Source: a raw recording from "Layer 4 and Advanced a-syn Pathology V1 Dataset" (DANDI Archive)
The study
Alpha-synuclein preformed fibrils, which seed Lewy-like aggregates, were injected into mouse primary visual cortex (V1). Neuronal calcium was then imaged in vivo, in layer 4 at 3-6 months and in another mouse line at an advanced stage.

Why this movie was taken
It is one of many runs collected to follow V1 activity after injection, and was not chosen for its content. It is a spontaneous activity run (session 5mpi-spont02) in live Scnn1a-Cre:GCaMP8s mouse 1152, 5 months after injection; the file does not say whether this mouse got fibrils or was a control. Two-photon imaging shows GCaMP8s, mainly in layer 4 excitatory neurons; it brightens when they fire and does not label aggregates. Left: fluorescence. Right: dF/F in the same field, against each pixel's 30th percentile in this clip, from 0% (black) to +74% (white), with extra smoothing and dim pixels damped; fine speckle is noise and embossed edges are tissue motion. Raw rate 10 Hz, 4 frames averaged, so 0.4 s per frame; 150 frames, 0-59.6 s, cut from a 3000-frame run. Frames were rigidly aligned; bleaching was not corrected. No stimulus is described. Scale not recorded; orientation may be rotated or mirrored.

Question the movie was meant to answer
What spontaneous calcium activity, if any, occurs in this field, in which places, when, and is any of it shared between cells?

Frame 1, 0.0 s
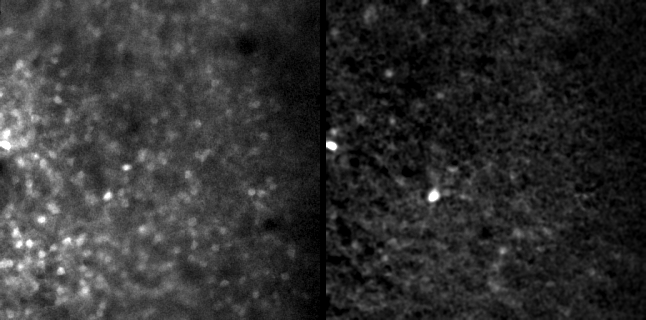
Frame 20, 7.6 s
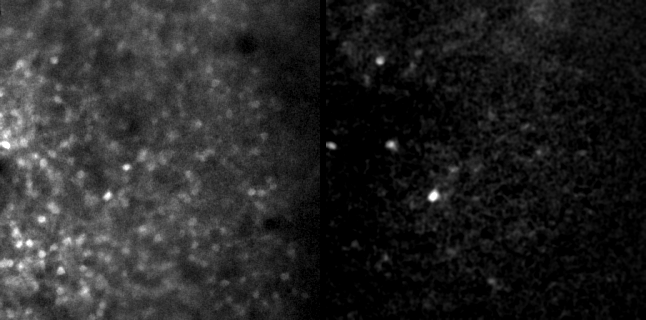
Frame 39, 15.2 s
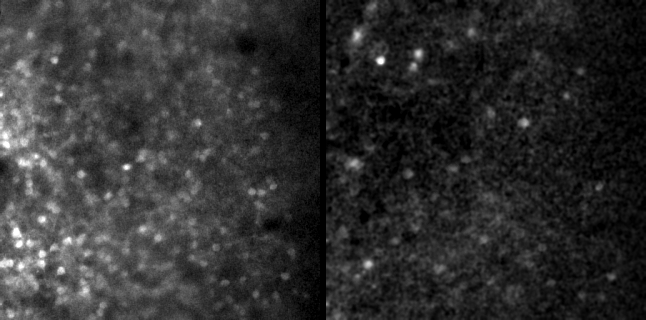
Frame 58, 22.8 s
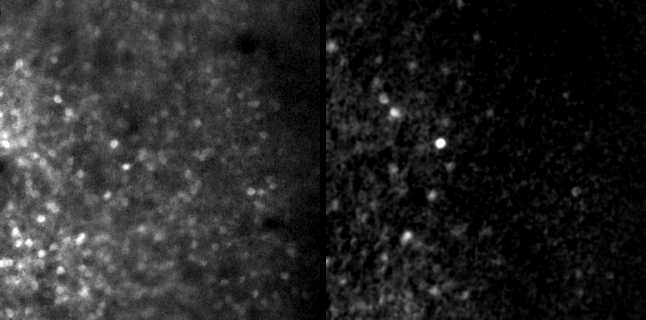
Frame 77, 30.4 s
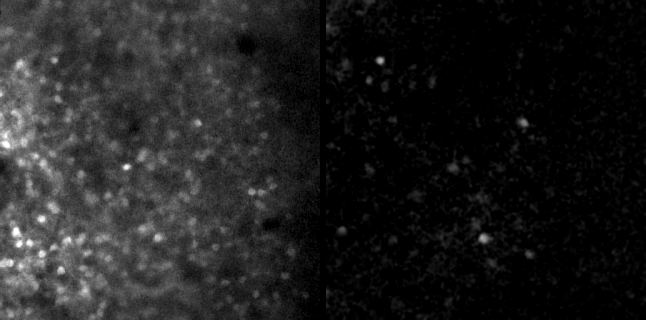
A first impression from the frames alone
A steadily bright cell loses about half its raw contrast and briefly recovers, hidden in dF/F. Seen: the soma is bright in raw fluorescence until about 36 s, is at about half contrast by 45 s, partly recovers at 47.2-48.0 s, then shows as a dark dF/F patch to the end. Resting neighbours hold. Inference: tonic firing or persistently high calcium may be ending, so this would be a silencing event that burst detection misses. A calcium-overloaded or indicator-filled cell is another possibility. The brief recovery falls within a one-sided diffuse episode, so a local focus effect needs excluding, though lack of recovery at 54.4-56.0 s argues against focus alone.

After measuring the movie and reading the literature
One small bright cell dims by half
In a living mouse's visual cortex, one small, steadily bright spot, probably a neuron, lost about half its calcium-indicator glow over roughly eight seconds and briefly rebounded, most likely because a sustained calcium signal was ending; the cause was not tested and no link to disease can be made.

What could not be tested comes first: no spikes, calcium-independent label, axial position, injection status or full 300 s run were available. The cause is inferred from one object in one 60 s excerpt.

One object of 290 in this layer 4 field glows almost constantly for 34 s, then loses half its contrast, mostly between about 38 and 46 s. Fitted amplitude goes from about 640 raw units to 309, jumps to 462 at 47.2-47.6 s and ends at 319, with unchanged width and background. Of 20 neighbours, 19 end at 0.94-1.13; the twentieth (0.66) had its own early transients. The reader's observation holds. 'Hidden in dF/F' is half right: the panel shows the early state, not the low state or rebound.

Focus was the main worry, and some measurements favour it. The object is the most compact of 185 fitted, so it may be a soma cap, a process or an unusual filled cell. Tissue similarity drifts late and correlates 0.69 with the dimming; a motion pattern recurs at the rebound; some late frames are displaced beyond any early frame. However, late and early frames with equally matched surroundings still differ, 0.52-0.64 against 0.95-1.05, and motion modes predict 1.02 late where 0.57 is measured.

Processing: averaging four frames could blur fast events but not create an 8 s fall. Whole-field rigid alignment moved at most 1 px; a 1 px shift costs 2%. The left panel has no baseline subtraction, so dF/F scaling cannot cause it, and clipping understates it. Excerpting does limit the claim: the plateau's start and later recovery lie outside the clip, and the dark dF/F patch is a product of the within-clip baseline.

The best reading is that a sustained calcium signal was ending, with one brief rise afterwards. A calcium-loaded or indicator-filled cell remains possible, and it ends still bright, so 'silenced' is too strong.

Comparable steps are rare but not unique: one other cell here (up), and by my judgement 2 of 12 flagged among 1,431 objects in five other movies. Those in 16239268 cluster in time and may be drift.

The record does not mention the event. Slow single-neuron changes over tens of seconds are established in mouse cortex (PMC6458908). What is left as new is one example, with no supported link to synuclein.

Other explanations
1. Axial drift of a small object, about 7%. For: most compact object of 185; image similarity slips from 0.944 to 0.926 late and correlates 0.69 with the object after frame 85; a pattern shared with the 22.8 s motion event appears from 44.5 s (r=0.37), most at the rebound (0.51); late frames reach further along the late pattern (median 14, maximum 35) than early frames (maximum 22), so the most displaced late frames have no early match. Against: matched frames still differ by about 40%; r=0.18 with that event during the main fall; 11 other compact objects end at 0.86-1.06. A purely local axial shift is not excluded.
2. Calcium-overloaded, indicator-filled or unhealthy cell, about 12%. Compact and still bright at the end; the time course does not separate this from healthy activity.
3. Bleaching or indicator loss, about 4%. Flat 34 s plateau, late abrupt fall, partial rebound, 19 of 20 neighbours steady; partial indicator loss plus a transient is not formally excluded.
4. Processing artefact, about 2%. See full report.

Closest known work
Nearest: PMC6458908 (opened, passages only). Same: firing of single mouse cortical neurons changes over tens of seconds. Differs: spikes, mainly medial prefrontal cortex, no calcium plateau, no fibrils. Left as new: only one example of a near-constant indicator plateau that ends, in V1 of this line.
PMC9699699 (opened, passages): indicator-filled neurons with abnormal spontaneous calcium in vivo and occasional ultralong signals in culture. Differs: GCaMP6m virus; ultralong events in vitro; no step-down.
PMC8643497 (opened, passages): more spontaneous layer 2/3 activity in somatosensory cortex after fibrils. Differs: population transients; no plateau ending in passages read.
PMC11785254 (opened, passages): higher spike rates in motor cortex after fibrils. Differs: electrophysiology, no single-cell switching in passages read.
PMC5955878 (not opened, abstract): V1 neurons reduce activity in absence seizures; a population event.

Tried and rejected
Focus index, local shift, blur/shift simulation; drift patterns; matched tissue state and motion-mode prediction; clipping. Reciprocal switching with the cell at x=156, y=61 (up 2.3x at about 34 s): slow correlation -0.74 but frame-to-frame 0.02, one coincidence. The rebound decay fit was degenerate, so no time constant is claimed. Re-finding the field in other movies failed.

